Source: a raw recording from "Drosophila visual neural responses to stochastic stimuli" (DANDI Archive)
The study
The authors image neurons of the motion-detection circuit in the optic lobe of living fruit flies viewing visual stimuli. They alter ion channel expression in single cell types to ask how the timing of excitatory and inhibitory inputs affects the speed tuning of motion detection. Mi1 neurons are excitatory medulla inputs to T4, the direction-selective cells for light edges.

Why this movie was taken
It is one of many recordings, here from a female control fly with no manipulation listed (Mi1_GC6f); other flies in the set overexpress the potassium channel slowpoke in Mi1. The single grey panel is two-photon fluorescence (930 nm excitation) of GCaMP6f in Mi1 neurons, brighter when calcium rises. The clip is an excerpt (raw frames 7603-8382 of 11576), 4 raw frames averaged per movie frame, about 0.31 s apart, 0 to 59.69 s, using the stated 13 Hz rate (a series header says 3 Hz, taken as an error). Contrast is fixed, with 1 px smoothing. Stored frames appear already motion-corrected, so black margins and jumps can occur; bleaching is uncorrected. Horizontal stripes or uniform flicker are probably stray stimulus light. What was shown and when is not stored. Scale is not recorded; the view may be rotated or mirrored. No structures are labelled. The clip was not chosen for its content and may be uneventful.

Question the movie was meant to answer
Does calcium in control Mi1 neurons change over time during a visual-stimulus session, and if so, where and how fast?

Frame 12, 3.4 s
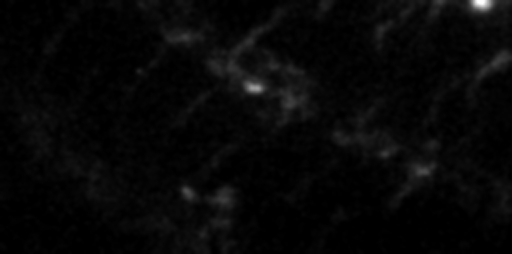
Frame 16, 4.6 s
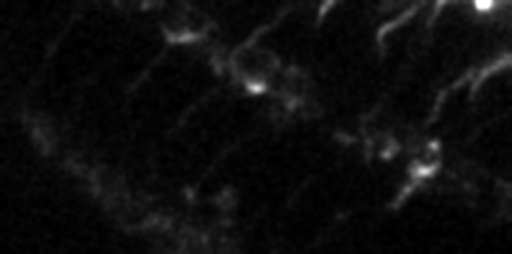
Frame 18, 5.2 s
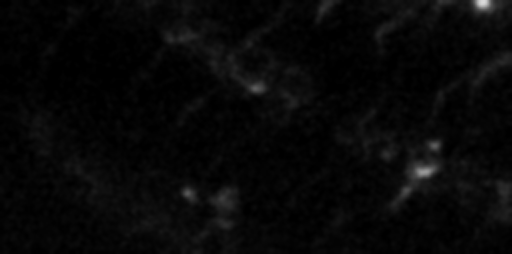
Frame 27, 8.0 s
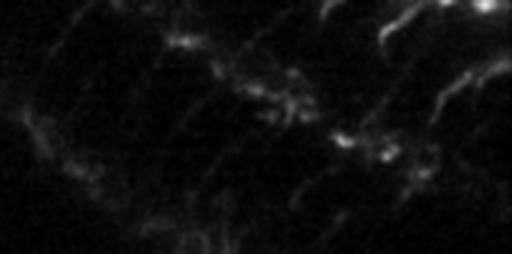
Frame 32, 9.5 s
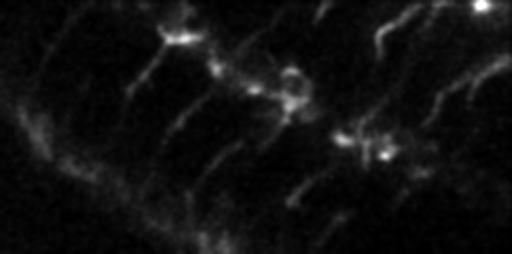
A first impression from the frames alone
One non-following patch appears to lie on the path of the smaller loop's own axon. When the smaller loop's axon is traceable far toward the lower band (40.9, 49.2, 52.6 and 59.7 s), its distal end reaches about the place where the patch appears at 3.4, 5.2, 25.2 and 43.7 s. At 52.6 to 52.9 s the patch emerges near the end of that axon, and at 49.2 s a process continues from this place into the lower-band arbors. The notes suggested a different cell with opposite responses. Inference: the patch could instead be a varicosity or steep bend of the same Mi1. Either one part of a Mi1 then brightens while its arbor dims, which would be unusual, or the plane moves along depth during the falls and catches this bend. The second reading is more likely and would mean that some fast falls include movement. A different neurite overlapping in projection remains possible.

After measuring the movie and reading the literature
Two opposite-signal fibres probably overlap at one spot
In one fly, a small spot in the visual brain glows in 6 of 6 phases when the nerve fibre crossing it is dim, most likely because a second branch with a different response lies at the same place, though this single-plane movie cannot prove it.

The decisive tests cannot be run: there is no z-stack, sparse label or structural channel, so two separate fibres are inferred. This is one site in one fly.

Mi1 cells here brighten and dim about every 33 frames (10 s). The first reader noticed a small patch, bright when its neighbours are dim, on the path of a Mi1 axon, and favoured focal movement.

The geometry is real: the smaller loop's axon reaches the patch, bends and enters the lower arbors. So is the opposite sign: in 6 of 6 cycles the patch is brighter in the dim phase while the axon above and below is dimmer. Correlation with the loop base is about +0.8 on either side of the patch and -0.44 at it.

A second neurite is the best reading (about 0.75). In 6 of 6 dim phases the patch fluctuates with an off-axis patch (mean r 0.57), but not positively with 12 other regions on average. A two-regressor map separates them from the axon. Once, at frames 160-162, the site brightened with the axon while the off-axis patch stayed flat. Against: the two patches do not covary in lit phases, drift oppositely, and one decomposition leaves 28% of the patch in a component that follows the loop moderately.

Focal movement is the main rival (about 0.15). An in-plane shift accompanies the cycle, and in one dim phase the patch opposes many structures frame by frame, so some movement is likely mixed in. It does not explain the slow change: that survives in 11 of 11 shift-matched bins and 7 of 7 bins matched on weakly driven structures. Neurite widths hardly change, but that test is insensitive to small defocus.

Could processing make it? Projection within the optical section is the proposed cause. Averaging four frames, smoothing and registration blur can mix the fibres but do not readily invert a local signal. The excerpt limits this to six cycles.

None of 5 other movies shows a spot of similar strength; planted ones in dim foreground were found in 57 of 60 trials, but weak ones on bright fibres were mostly missed.

Cell identity and cause are untested. Mi9 is active in darkness and stops at light (PMC8891015) and shares columns with Mi1 (PMC5435463); a cell in another stimulus phase also fits, since another cell in view is brighter in the dim phases. The stimulus is not stored and the source paper could not be opened. The practical point is modest: a region drawn on this bend would probably mix two signals.

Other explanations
1. Focal-plane movement at the falls (first reader's preference): about 0.15 as main cause; a minor contribution is likely.
For: phase-locked in-plane shift (dx about -1 to +0.8 px across falls; motion alone R2 0.34 and 0.28 of patches 1 and 2, and for patch 1 more than the arbor trace, 0.20). In 25 frames near the median shift r with the loop base weakens to -0.17 and -0.34. In the third dark phase (frames 79-92) patch 1 opposes several separate structures frame by frame (r -0.83 to -0.91), as plane jitter would give.
Against: 11 of 11 shift-matched bins (16 pairs) and 7 of 7 brightness-matched bins (31-32 pairs) keep both patches brighter in the dark. The fast fluctuation changes patch 1 by 0.023 of its mean per sd against a slow step of 0.36, while the bright spot and ring, which follow it (0.134, 0.089), change only -0.12 and -0.04 between phases. Centres of 7 of 7 neurites stay within 0.6 px and widths within 0.35 px, but a simulated 1.5 px blur changes widths only by 0.3, so widths exclude only large defocus.

2. One Mi1 with a bead opposite to its own axon: about 0.06. Against: the axon on both sides follows the loop; off-axis patch 2 shares the signal; the bead brightened with the axon at frames 161-162.

3. Other artefact (stray light, registration): about 0.04. Against: local, absolute rise, 6 of 6 cycles; r -0.41 and -0.56 after shift correction.

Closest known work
Nearest: PMC8891015 (opened). Voltage recordings: Mi1 is positively, Mi9 negatively correlated with luminance; Mi9 keeps some activity in darkness that ceases at light. Same: opposite signs among columnar T4 inputs. Differs: voltage in targeted cells. Left as new: only one instance of an opposite-sign spot on a Mi1 axon's path in a calcium recording.

PMC7069908 (opened): review; T4/T5 inputs respond with increases or decreases; Mi9 OFF-centre, low-pass.

PMC5435463 (opened): EM; Mi1, Mi4, Mi9 and C3 are unicolumnar with arbors in M10, so close overlap is plausible. No physiology.

PMC6079023 (opened): Mi1 calcium falls in layers 8-10 when L1 is activated; no opposite spot in the passages read.

PMC8371135 (opened): contrast-opponent T5 inputs. PMC7485980 (opened): contamination by non-specific driver labelling, in cell sorting.

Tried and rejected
- Circular-shift null: useless, because the global signal is periodic.
- Patch 1 centroid difference between states (y +1.3 px): fixed structures moved about (-1.1, +0.8) between the same frame sets, so not evidence for two positions.
- Patch 2 falling before arbor 1 rises (e.g. 25.7 against 27.2): depends on threshold, and patch 1 crosses its own threshold many times per cycle; not used as support.
- Lags cannot separate inversion from a half-cycle phase shift (cycle about 33 frames).
- First planted-spot test was weak; repeated with spots scaled to the foreground.
- First registration script failed and was rewritten.
- Correction to my first draft: 7 of 7, not 6 of 7, neurite centres are within 0.6 px.

